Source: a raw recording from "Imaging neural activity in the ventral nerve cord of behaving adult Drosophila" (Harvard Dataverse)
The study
The authors open the dorsal thorax of adult flies and use two-photon microscopy to record neurons of the nerve cord and neck connective while the tethered fly moves its legs on a spherical treadmill.

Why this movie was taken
It is one whole trial of many, collected to assess the functional properties of Moonwalker Ascending Neurons, which project from nerve cord to brain; earlier activation experiments implicated them in backward walking. Left: x-z cross-section of the neck connective, GCaMP6s (cyan, calcium) and tdTomato (red, activity-independent); white is both. The line labels a dorsal and a ventral pair, but spots are not individually identified. Shared shifts or brightness changes suggest tissue motion, which remains. 0.104 µm/px horizontally; depth scale unknown. Right: simultaneous infrared side view, one snapshot per frame; computed yellow tint marks pixels that moved; black where video is missing (covers 0.8-245.4 s). 300 frames, 0.821 s apart, each the mean of 2 scans, smoothed; steps and walking direction are not resolved. Behaviour is spontaneous apart from an air puff at 33.4 s. No control group.

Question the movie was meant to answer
Does calcium in these axons change over the trial, and how do any changes relate to the fly's movements?

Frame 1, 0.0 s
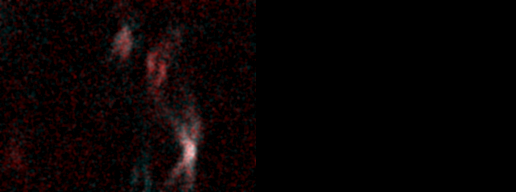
The neck connective is the cable of axons linking the nerve cord to the brain, and this plane cuts across it, so axons running headward appear as patches of cytoplasm. The labelled cells include Moonwalker Ascending Neurons, a dorsal and a ventral pair, which carry signals from the leg and body circuits up to the brain. When such an axon fires, calcium enters through voltage-gated channels and GCaMP6s brightens within a fraction of a second, then fades over a second or more; tdTomato reports only how much labelled axon lies in the plane. Activating these neurons in other work implicated them in backward walking; this trial asks whether their own calcium follows the fly's spontaneous movements or the later air puff.

At the start the axons give only a baseline. One compact profile and a larger, branched-looking one carry both markers, while the profile between them is dominated by tdTomato, suggesting low calcium there, or simply less GCaMP6s. The branched profile is brightest in both markers, so its brightness need not mean firing; probably more labelled membrane and cytoplasm lie there. Which profile belongs to which pair is unknown. Video has not begun, so the fly's behaviour cannot yet be judged.

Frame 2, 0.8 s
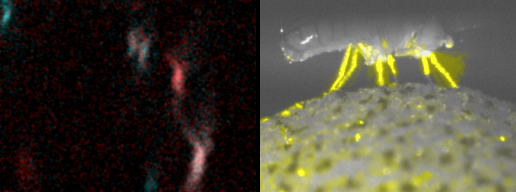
The fly is moving its legs: several legs and patches of the ball's surface register motion, so it is probably turning the treadmill, though whether forward or backward cannot be read. Leg and body movements also push on the neck connective. All three axon profiles have shifted the same way, by roughly 2 µm sideways, and changed shape in both markers, as expected if the tissue moved through the imaging plane.

The compact profile now looks richer in GCaMP6s relative to tdTomato, which could be a small calcium rise accompanying movement. With its outline also changed and no earlier behaviour for comparison, that is only a possibility. The middle profile still shows mostly tdTomato, so movement alone has not brought an obvious calcium rise there. A GCaMP6s-rich patch has appeared at the edge of the field beyond the compact profile and probably slid into view with the shift; a separate, fainter GCaMP6s-rich patch beside the large profile was already there. The large profile is now a slender strand, so its earlier branched look was probably partly motion rather than true branching.

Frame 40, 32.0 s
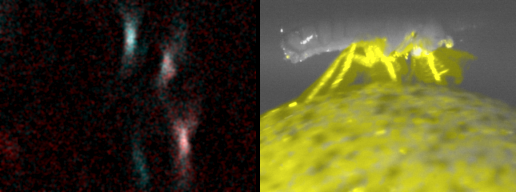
The axons respond to different parts of walking. While the fly turned the ball at about 6 s, the large profile carried appreciable GCaMP6s. By 11.5 s the ball was still and only the forelegs moved, probably reaching or grooming, and all three profiles became tdTomato-dominated. They stayed so while the underside of the abdomen tip moved at 14.0–18.1 s.

Walking resumed at 19.7 s. The large axon gained GCaMP6s from the next frame, about sixfold relative to tdTomato by 22.2 s, and a GCaMP6s-rich patch beside it rose in step. The compact and middle axons stayed low through about 5 s of that walking, then surged together at 25.5–26.3 s, severalfold, just as the abdomen tip flexed. All this precedes the puff, so it is spontaneous. Tissue shift changes the profiles' shapes, but tdTomato holds steady while GCaMP6s changes, which motion explains poorly.

The large axon probably reports walking itself, whereas the compact and middle pair probably need something rarer, such as a manoeuvre that also flexes the abdomen. Whether they drive it or monitor it is unresolved. The middle profile's early tdTomato dominance now looks more like low calcium than a lack of GCaMP6s.

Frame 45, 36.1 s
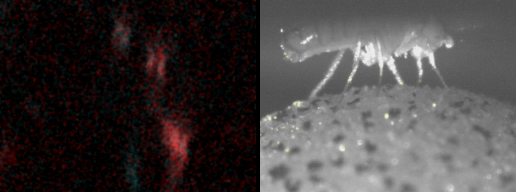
Two of the axons begin to lose calcium before the fly stops walking, and the third waits for the halt. The ball was still turning at 32.8 s, though its sharper surface suggests it was slowing; by then the compact and middle axons had together lost about a third of their GCaMP6s signal relative to tdTomato. The large axon was still at its walking level. By 33.7 s all visible legs were planted and have stayed so, and only then did the large axon fall, losing more than half by 36.1 s. This fits a large axon tied to walking itself and a compact–middle pair whose input had already weakened.

The halt straddles the puff at 33.4 s, so the puff may have triggered it or merely coincided with it. No profile shows a calcium rise after the puff, so these axons are not obviously signalling the air stimulus itself.

The gradual fading probably combines falling spike rates with calcium clearance and slow GCaMP6s unbinding. tdTomato persists meanwhile, arguing against simple loss from the plane. At 36.1 s the profiles shift and spread together despite still legs, so tissue motion clouds this last frame.

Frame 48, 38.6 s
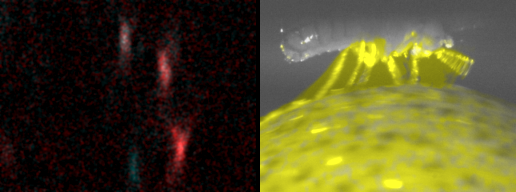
The fly restarts walking, but its axons have not yet clearly followed. The legs stay planted through 36.9 s; by 37.8 s they are stepping, with a foreleg swung forward and the ball displaced, and by 38.6 s the ball's surface is streaked, so the fly is turning it fast, in an unresolved direction.

At 37.8 s all three axon profiles are still tdTomato-dominated, so no detectable calcium rise preceded this bout. At 38.6 s the compact profile is paler and longer, perhaps the start of GCaMP6s recovery, but it was similarly pale at 36.1 s. The middle and large profiles remain low. This fits axons that report walking once it is under way better than axons that launch it, although GCaMP6s could miss a brief or weak early burst.

Vigorous leg movement here brings no matching GCaMP6s jump, which argues against motion alone causing the earlier brightening. The profiles tightened again by 36.9 s, so the spread at 36.1 s was a passing tissue shift.

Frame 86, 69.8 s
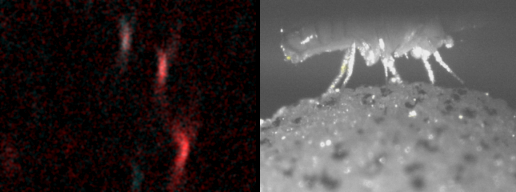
The axons go through two more walking cycles, and the compact and middle ones surge only at particular moments within them. In the bout under way at 38.6 s, both jump together at 40.2–41.0 s, the middle nearly threefold, as the abdomen tip flexes again; they are already declining by 43.5 s. The large axon rises over the same seconds. By 45.2 s the fly stands and all three drain.

Walking restarts at 50.1 s. The large axon regains GCaMP6s within a frame and holds it, while the other two rise only partly. They surge at 57.5–59.1 s, again with abdomen flexion, and stay high until the ball slows at 64.8 s. At 55.0 s the underside of the tip moves instead, and calcium barely changes, so flexing of the whole tip matters more. The repeated order, as at 20–26 s, suggests that walking itself drives the large axon and a rarer act drives the other pair.

From 65.7 s the fly stands and calcium drains; the compact and middle axons both halve in about 3 s, so the compact one looks brighter for longer mainly because it starts higher. Tissue shifts and reshapes the profiles, but cannot easily explain this axon-specific order.

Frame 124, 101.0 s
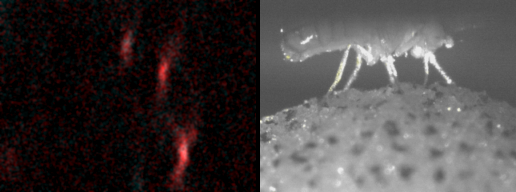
The axons separate clearly into two activity patterns. The large one follows walking: its GCaMP6s rises about threefold relative to tdTomato soon after stepping resumes at 72.2 s, falls when the ball is still at 85.4 s, returns with walking by 90.3 s, peaks at 96.9 s and is draining at the present halt. The GCaMP6s-rich patch beside it waxes and wanes similarly, so it may be another walking-related axon.

The compact and middle axons stay low for about 5 s of that walking, then surge together at 78.8–80.4 s, three- to fourfold, just as the abdomen tip flexes. They remain elevated at 85.4 s with only the forelegs moving, then drain through the renewed walking of 88.7–96.1 s, when no comparable flexion appears. Walking is therefore not enough for them; they probably need a manoeuvre that involves the abdomen, such as pushing or a change of direction, which this view cannot identify. Slow calcium clearance and GCaMP6s unbinding probably carry the signal past the surge.

Tissue shifts move the profiles together, yet cannot easily make the large axon rise while the other two fall.

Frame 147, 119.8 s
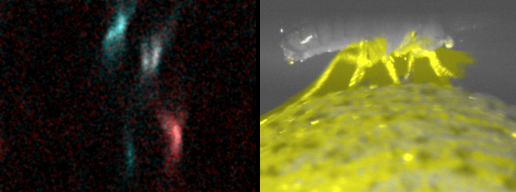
The compact and middle axons produce two further calcium surges within a stretch of leg and ball movement, so walking alone does not set their activity. At 104.2 s the fly is turning the ball fast, and through 107.5 s both axons stay near their resting level. The abdomen tip then flexes at 108.4–109.2 s and both rise about threefold or more by 110.0 s. They decline together through 113.3 and 116.5 s while the legs keep moving, then rise again at 119.8 s, one frame after another flexion. Each surge so far has come with this abdominal act, which makes a shared input tied to it likely, though the frames are too slow to say which comes first.

The large axon behaves differently: it climbs nearly fourfold from its low resting level within about 2.5 s of this bout's start, then sags while the fly still walks. It therefore marks the start of walking more than its continuation here, and stays tdTomato-dominated only because its gain is small. The edge patch rises with the surge at 110.0 s and stays above rest.

Tissue shift probably explains the middle profile's two strands at 119.8 s, but GCaMP6s rises without a matching tdTomato rise, favouring genuine calcium entry.

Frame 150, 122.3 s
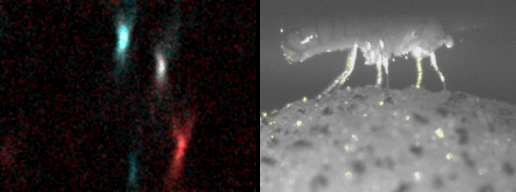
The fly brings this bout to a halt, but calcium in the compact and middle axons outlasts it. The legs are still stepping at 120.6 and 121.5 s while the ball's surface sharpens as it slows; by 122.3 s the legs are planted and the ball is nearly still. Both axons stay rich in GCaMP6s throughout. Since the halt is under a second old, the signal need not mean continued firing: slow calcium clearance and GCaMP6s unbinding could carry it over. The middle axon may be tilting slightly back toward tdTomato, but that change is within frame-to-frame flicker.

The large axon remains tdTomato-dominated through both the stepping and the stop, so it takes no visible part in this surge. The edge patch is slightly dimmer, too little to call.

The middle profile's two strands become one by 120.6 s as all the profiles shift, supporting tissue motion as their cause. The sharper, more concentrated compact profile probably reflects steadier tissue too, rather than a fresh calcium rise.

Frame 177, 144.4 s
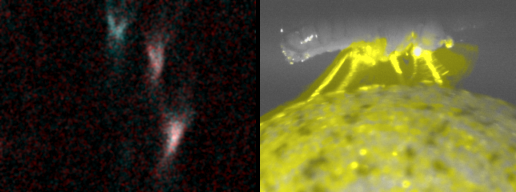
The compact and middle axons go through another calcium cycle, and the large axon then rises out of step. After the halt both drain in parallel, halving in about 5 s. The underside of the abdomen tip protrudes at 124.7–128.1 s during this decline, so that movement does not excite them. When walking resumes they are still low at 129.7 s, but the whole abdomen tip flexes at 129.7–130.5 s and both more than double; further flexions at 133.8, 135.5 and 138.7–139.5 s accompany their highest level, which carries into standing at 140.4–141.2 s.

The large axon gains less at first, then climbs from 135.5 s and is high at 139.5 s. It dips as the fly stands, then rises again by more than half at 142.8 s with the legs planted, after one leg has briefly twitched, and just before the fly moves off at 143.6 s. This may be activity that precedes walking, but one frame cannot establish that. At 144.4 s the fly turns the ball fast and the large axon stays high while the other two fall. Shared tissue motion cannot easily produce opposite changes.

The edge patch fades as the large axon brightens, so they need not be a matched pair, though it may have shifted out of view.

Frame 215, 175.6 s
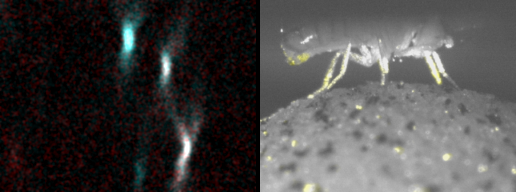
The axons show both of their activity patterns and end this interval high together. The large axon keeps climbing through the fast walking after 145.3 s and reaches its strongest GCaMP6s share of the trial so far at about 148.6 s. The compact and middle axons meanwhile fall to a low at 147.0 s, then more than double (compact) or nearly double (middle) at 147.8 s, as the abdomen tip flexes. Both lose about a third by 155.1 s though the ball still turns, and all three are tdTomato-dominated or pale during quiet standing at 160.0 s.

Walking resumes at 162.6 s. The compact and middle axons stay low until 164.2 s and surge at 165.0 s, again with flexion. The large axon climbs too, about fourfold by 169.1 s, though it is still weaker than the others. Further flexions at 169.1 and 174.0–174.8 s accompany renewed rises, and all three are high at 175.6 s.

The fly is almost still in that frame, but its legs were moving less than a second earlier, so calcium left from stepping and the last flexion can explain the high. The two groups can therefore rise together when both kinds of movement occur. The doubled strands at 165.0 s are probably tissue motion between averaged scans.

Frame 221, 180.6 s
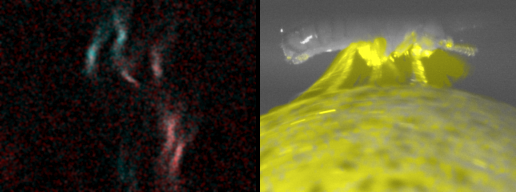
The axons' shared calcium high drains away while the fly stands, and the next walking bout begins before any of them clearly recovers. The legs stay planted through 178.9 s as GCaMP6s falls relative to tdTomato in all three axons, the compact and middle ones by roughly a third or more. The compact axon remains GCaMP6s-rich because it started higher. This gradual decline fits ended or reduced firing, followed by calcium clearance and slow GCaMP6s unbinding.

The abdomen keeps moving throughout the decline, but in a different way: the underside of its tip protrudes and shifts slowly, rather than the whole tip flexing as it did during the surges. Such movement at rest does not sustain these axons, whereas flexion during leg movement remains linked to their rises.

At 179.7 s the legs and ball move abruptly, and by 180.6 s the fly turns the ball vigorously, yet the middle and large axons remain tdTomato-dominated. As at 37.8 s, no detectable rise precedes walking, although a brief burst could escape GCaMP6s. The split strands probably reflect tissue motion between averaged scans, making absolute brightness unreliable here.

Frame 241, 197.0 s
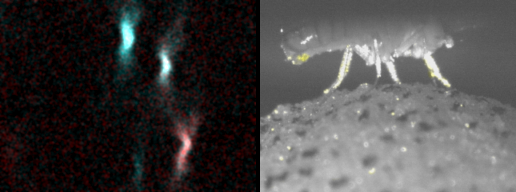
The axons complete one calcium cycle with walking, then all three rise again late in the next bout. The abdomen tip flexes repeatedly at 181.4–183.8 s as the fly steps, and the compact and middle axons climb to a peak at about 183 s, with the large axon also gaining. All decline through standing at 186.3 and 188.8 s; the compact and middle axons halve over about the same time, and the large one slightly sooner.

When fast walking is under way again at 191.2 s, all remain low. The large axon starts to gain by 192.1 s. The compact and middle axons begin rising at 192.9 s as the abdomen tip flexes, and rise further with stronger flexions at 194.5–195.3 s. All three peak at 196.2 s, the large one about fivefold above its start, while some leg movement continues. At 197.0 s the legs are planted and the signal is already falling, so this high is left over from the bout rather than produced by standing. Flexion and stepping are the likelier sources, although which commands which is unknown.

Steadier tissue probably sharpens the profiles, but doesn't explain their shift toward GCaMP6s. The edge patch fades during standing and returns with walking, again suggesting a walking-related axon.

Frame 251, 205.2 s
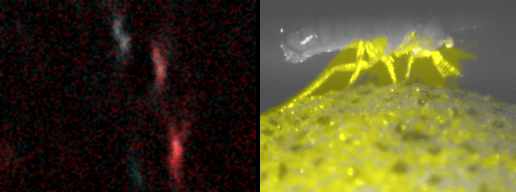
The axons' calcium drains away during standing, and the fly then launches into vigorous leg movement with all three axons low. From 198.6 to 203.5 s its legs stay planted. The large axon halves within about 2.5 s of the halt, the middle one in about 5 s, and the compact one in 6–7 s. The compact axon starts far higher, and its brightest part is near the top of the recorded range, so part of its apparent persistence may be measurement rather than longer firing. A decline this slow probably reflects firing that tapers off as well as calcium clearance and GCaMP6s unbinding.

The abdomen tip is nearly quiet during the decline, as expected if its flexing during the bout was tied to the preceding rise.

At 205.2 s a hind leg is stretched far back and the ball is moving, yet no axon has clearly regained GCaMP6s. As at 37.8 and 179.7 s, no detectable rise precedes movement. Nor has the abdomen flexed yet. All the profiles shift together, as tissue motion would cause; the edge patch's faint return may share that cause.

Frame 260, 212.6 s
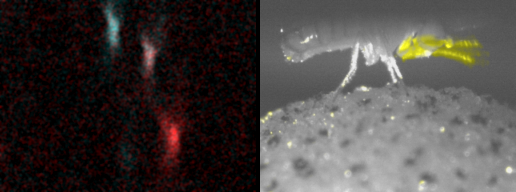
The compact and middle axons gain calcium about 3 s into this walking bout, as the abdomen flexes, then begin to lose it while only the forelegs move. At 206.0 s both are still low despite vigorous stepping. At 206.8–207.6 s the abdomen tip flexes strongly, and by 207.6 s GCaMP6s has about doubled in both relative to tdTomato. The signal stays high with the legs planted at 208.5 s. Such a fast rise suggests a burst of firing during the flexion and the accompanying slowdown of the ball, and it again comes after seconds of walking without flexion in which these axons were silent.

The large axon had gained a little by 206.8 s, before the other two, and then loses it. The edge patch brightens strongly at 207.6 s and fades sooner than the compact axon, further supporting a separate axon there.

After a brief leg adjustment at 209.3–210.1 s, the fly lifts its forelegs, probably to groom. The compact and middle axons decline together by 212.6 s, so foreleg movement alone does not sustain their calcium. The split and ring-shaped profiles probably reflect tissue motion.

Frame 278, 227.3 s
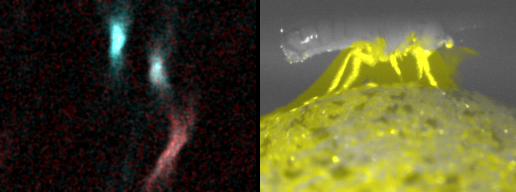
The compact and middle axons sink to low calcium through several seconds of foreleg movement, then fill with calcium once the fly walks and flexes its abdomen. From 215.0 to 220.0 s the ball is still and the forelegs keep moving, probably grooming, while all three axons are tdTomato-dominated or nearly so. This is the clearest sign yet that foreleg movement alone does not drive them. At 213.4–218.4 s the underside of the abdomen tip protrudes and shifts slowly, with one larger tip movement at 214.2 s, and calcium only falls. Abdominal movement during grooming or rest is thus not enough.

At 222.4 s the rear legs and ball begin moving with calcium still low. The abdomen tip flexes at 223.3–224.1 s, and the compact and middle axons rise steeply in those same frames, the compact one nearly fivefold by 224.1 s. Another flexion at 226.5 s precedes a further gain by 227.3 s. The surge is strong although the ball is turning, so it does not need a slowdown. The large axon follows slowly and modestly.

Tissue motion probably stretches the large profile, but explains the GCaMP6s gain relative to tdTomato poorly.

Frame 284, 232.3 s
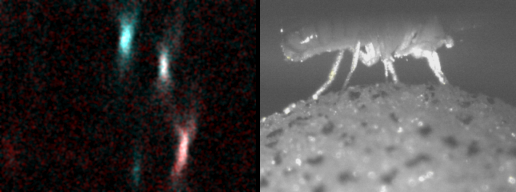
The fly walks vigorously for about 2.5 s and then stops, while calcium in the compact and middle axons outlasts the stepping. The abdomen tip flexes at 228.2–229.0 s, and both axons reach their highest GCaMP6s share of the trial so far at 229.0 s. Both are already declining by 229.8 s while the legs still drive the ball, so their peak belongs to the flexion rather than to the halt. The last leg movements fade at 230.6 s, and from 231.4 s the fly stands. By 232.3 s the compact axon has lost about 30% and the middle one about 40%; the compact profile is bright enough to approach the top of the recorded range, which can hide part of its fall. With standing under 2 s old, slow calcium clearance and GCaMP6s unbinding could explain the persistence.

The large axon gains slightly through the bout and into the first second of standing but does not build into a surge. The edge patch is faintly visible from 229.8 s into standing.

Tissue motion probably splits the profiles at 229.0 and 230.6 s, and steadier tissue then makes them compact again, so their sharper look during standing is not new calcium.

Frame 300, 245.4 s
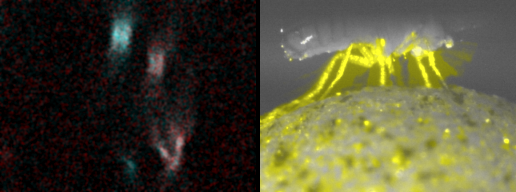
The axons complete one more calcium cycle: it drains during standing, stays low as walking starts, then rises within the bout. By 234.7 s, with legs still planted, all three have paled. At 236.4 s the fly already turns the ball fast, yet none has risen, so no detectable rise precedes walking, though a weak burst could escape GCaMP6s.

At 237.2 s the compact and middle axons each gain about half again, with no clear abdominal flexion. This is a smaller step than the earlier surges, and shows that flexion is not strictly required. They rise further by 240.5–241.3 s, after only a faint movement of the abdomen's upper surface at 238.8 s. Both then decline together by 245.4 s, across a pause in stepping at 244.6 s and its resumption. The large axon more than doubles as walking proceeds and is still high at 244.6 s, again following walking more closely than the other two.

Over the trial, the large axon probably carries feedback about walking itself, while the compact and middle pair probably report, or help produce, a less frequent act that usually flexes the abdomen. Tissue motion probably produces the split profiles and the final dimming in both markers.

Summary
The labelled axons, including Moonwalker Ascending Neurons, carry nerve-cord signals to the brain. Firing admits calcium, which GCaMP6s reports with a lag, while tdTomato shows how much axon lies in the plane. In this trial the fly alternated between walking, standing and foreleg movement, probably grooming, and axonal calcium cycled repeatedly.

The axons fall into two groups. The compact and middle axons rise and fall almost as one (correlation 0.97), as two members of a left–right pair might. Walking alone often leaves them low for 3–5 s; then they surge severalfold as the abdomen tip flexes, as at 25.5, 40.2, 57.5, 78.8, 108.4, 129.7, 165.0, 206.8 and 223.3 s, and drain over several seconds. The large axon is coupled more to walking itself, usually gaining GCaMP6s within about 2.5 s of a bout's start (20.5, 50.9, 73.9, 104.2 s) and falling when the fly stands. No visible response followed the puff at 33.4 s, which coincided with a halt.

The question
The movie answers partly. Calcium clearly changes: GCaMP6s rises and falls against steady tdTomato, which tissue motion explains poorly. The large axon broadly follows walking. For the compact and middle axons, walking is not enough: over about 1.6 s their GCaMP6s-to-tdTomato ratio grew by roughly 75–80% around walking frames with abdominal flexion, against 6–7% around those without. Slow protrusion of the underside of the abdomen tip at rest (14.0–18.1, 124.7–128.1, 176.5–178.9 s) and foreleg movement (215.0–220.0 s) bring no rise, and highs seen during standing (175.6, 197.0 s) are left over from bouts that had just ended.

No rise was detected before walking except one in the large axon at 142.8 s, which favours feedback over initiation, though GCaMP6s may miss brief bursts. Frames 0.8 s apart cannot order flexion and calcium, so causation is open. In other flies these ascending neurons were more active during pushing on the ball and backward walking than during forward walking [PMC10076225]; the surges here may mark such acts, but this view resolves neither direction nor axon identity.

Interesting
1. Nearly every large surge of the compact and middle axons coincides with abdominal flexion during leg movement. The same coupling appears in another trial of this fly, where the large axon shows no significant link. I am confident in the coincidence, not in its cause. Flexion may accompany pushing or backing, or be reported or commanded directly. Exceptions are a smaller rise at 237.2 s without flexion and a tip movement at 214.2 s, during foreleg movement, without a rise. Faster imaging with ball tracking and abdomen tracking would test this, as would holding the abdomen still.

2. The two groups can move in opposite directions, as at 88.7–96.1 and 144.4–147.0 s, when the large axon rose or stayed high during walking while the others drained. This is secure and argues for different inputs, perhaps to the dorsal and ventral pairs. Labelling each pair separately would show whether identity explains it.

3. The large axon brightened by about half at 142.8 s with legs planted, just before the fly moved off at 143.6 s. It is a single case, with synchrony known only to about a frame, so my confidence is low. If repeated, it would mean this axon can anticipate walking; faster, synchronised recording of many bout starts would test it.

